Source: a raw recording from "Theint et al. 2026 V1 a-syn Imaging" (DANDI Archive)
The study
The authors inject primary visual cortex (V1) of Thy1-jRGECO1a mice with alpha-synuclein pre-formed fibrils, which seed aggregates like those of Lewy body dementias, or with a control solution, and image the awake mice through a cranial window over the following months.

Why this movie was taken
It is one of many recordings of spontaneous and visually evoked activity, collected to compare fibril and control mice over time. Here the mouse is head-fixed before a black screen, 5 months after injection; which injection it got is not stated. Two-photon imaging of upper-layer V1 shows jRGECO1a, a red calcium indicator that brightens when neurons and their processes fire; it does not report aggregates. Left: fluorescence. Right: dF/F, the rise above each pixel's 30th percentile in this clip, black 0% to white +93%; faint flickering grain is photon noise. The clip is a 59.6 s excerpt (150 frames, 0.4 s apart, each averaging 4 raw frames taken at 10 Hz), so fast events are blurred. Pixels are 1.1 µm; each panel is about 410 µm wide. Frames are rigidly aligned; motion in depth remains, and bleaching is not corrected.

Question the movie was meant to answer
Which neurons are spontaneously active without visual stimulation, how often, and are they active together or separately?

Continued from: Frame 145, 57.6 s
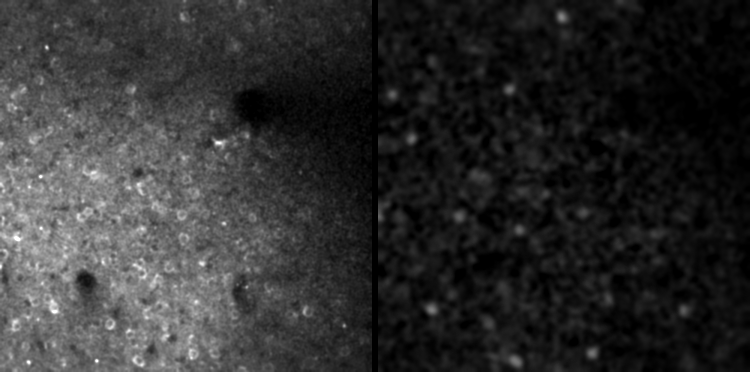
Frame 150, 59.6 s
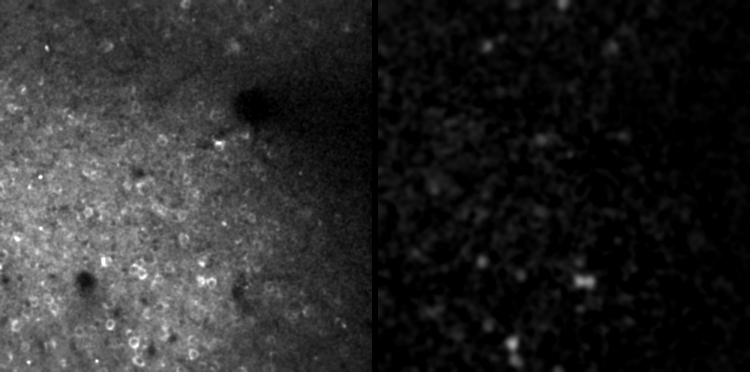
A local cluster of V1 neurons ends the clip as the sparse activity continues, but its members start and stop separately. At 58.0 s about ten scattered somata rise with a neuropil increase of about 11%. Rings stay clear, so shared synaptic input is the likely cause, though the bright body beside the large vessel dips and depth motion may contribute. One soma about 35 µm from the lower vessel nearer the dark area peaks at 58.4 s and is dimmer at 58.8 s, when a cell about 22 µm away begins to rise. At 59.2 s another soma, only about 11 µm from the first, is active, and so briefly is one near the other lower vessel. By 59.6 s the touching pair remains active while the cell that began at 58.8 s has nearly faded.

Low in the field one soma stays elevated throughout, probably from continued spiking, and a neighbour joins only at 59.6 s. The neuropil has meanwhile subsided to about 2%. Over the minute, spontaneous firing was mostly brief and often repeated, with individual timing riding on swings shared by many cells.

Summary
Pyramidal neurons of upper-layer V1 fire without visual drive through recurrent input and arousal; spikes admit calcium, which jRGECO1a reports and the cell then clears. Over this minute, activity passed among small, changing sets of somata. Most bursts lasted one or two 0.4 s samples. One soma stayed high from 22.0 to 23.6 s and another from 29.2 to 30.8 s, firing again at 32.0–32.4 and 33.2–34.8 s. Recognisable cells came back many times: a triangular soma at 1.2, 4.8, 8.8, 40.0 and 54.0 s, and others at 15.6, 18.8 and 23.6 s or 6.4, 14.8 and 16.8 s. Firing was busiest at about 29–35 s and 51.6–53.6 s. Near-silent lulls with rings still in focus came at 27.6, 42.0, 44.4, 50.0 and 55.2 s. The neuropil rose and fell with these phases, highest at 52.0 s (14–19% above baseline), then 32.4, 52.4 and 58.0 s, and lowest at 55.2 s (about 10% below). At 52.8 s activity paused for one sample and then resumed. The clip ended with a touching pair active near a lower vessel.

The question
The movie answers much of this within its limits. At any moment a scattered minority of visible somata was active: about six in a typical 0.4 s sample, none at 27.6 or 55.2 s and about twenty at 52.0 s. About three quarters of clear bursts lasted one sample, and over half of the sites with a clear burst fired more than once; true spike rates cannot be given because 0.4 s frames blur spikes and focus drifts. Activity was partly shared. The number of active somata varied from sample to sample nearly twice as much as independently timed cells would, and it rose with the neuropil (correlation 0.6–0.7), most clearly at 4.4, 32.4 and 52.0 s. Yet within a shared moment each cell started and stopped on its own, and pairs were only weakly correlated. Measured tissue shifts account for little of the neuropil change, though the tissue did move, notably around 28.4, 29.2 and 54.0 s. The clip cannot show any fibril effect, since the injection is unstated and there is no comparison.

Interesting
1. Close neighbours often overlapped but stopped separately (30.8–32.4 s, 53.2–54.0 s). Nearby somata were more correlated than distant ones (about 0.18 within 20 µm, 0.04 beyond 100 µm), but almost none of this remained once the local neuropil was removed. They may share local input, or simply the glow around them, while intrinsic excitability or inhibition sets burst length. I am fairly confident of the pattern, not the cause. Test with faster volumetric imaging and paired recordings.

2. The neuropil swings look like a slow common drive to the population. They recruit somata, and they are at least as large in a much steadier recording from another mouse, so motion need not cause them. In other V1 recordings neuropil is coherent over at least 200 µm while cell pairs are weakly correlated (PMC5519560), as here. Confidence that the swings are neural is good; a link to arousal or movement is a guess. Test with running and pupil recordings plus a calcium-insensitive reference fluorophore.

3. The body beside the large vessel stayed bright throughout and changed shape with focus rather than flaring like a neuron. It could be an autofluorescent perivascular macrophage, or a cell with accumulated indicator. I am fairly sure its changes are mostly motion, but its identity is a guess. Test with spectral imaging, a depth stack, and post-mortem staining for macrophage and lysosomal markers.

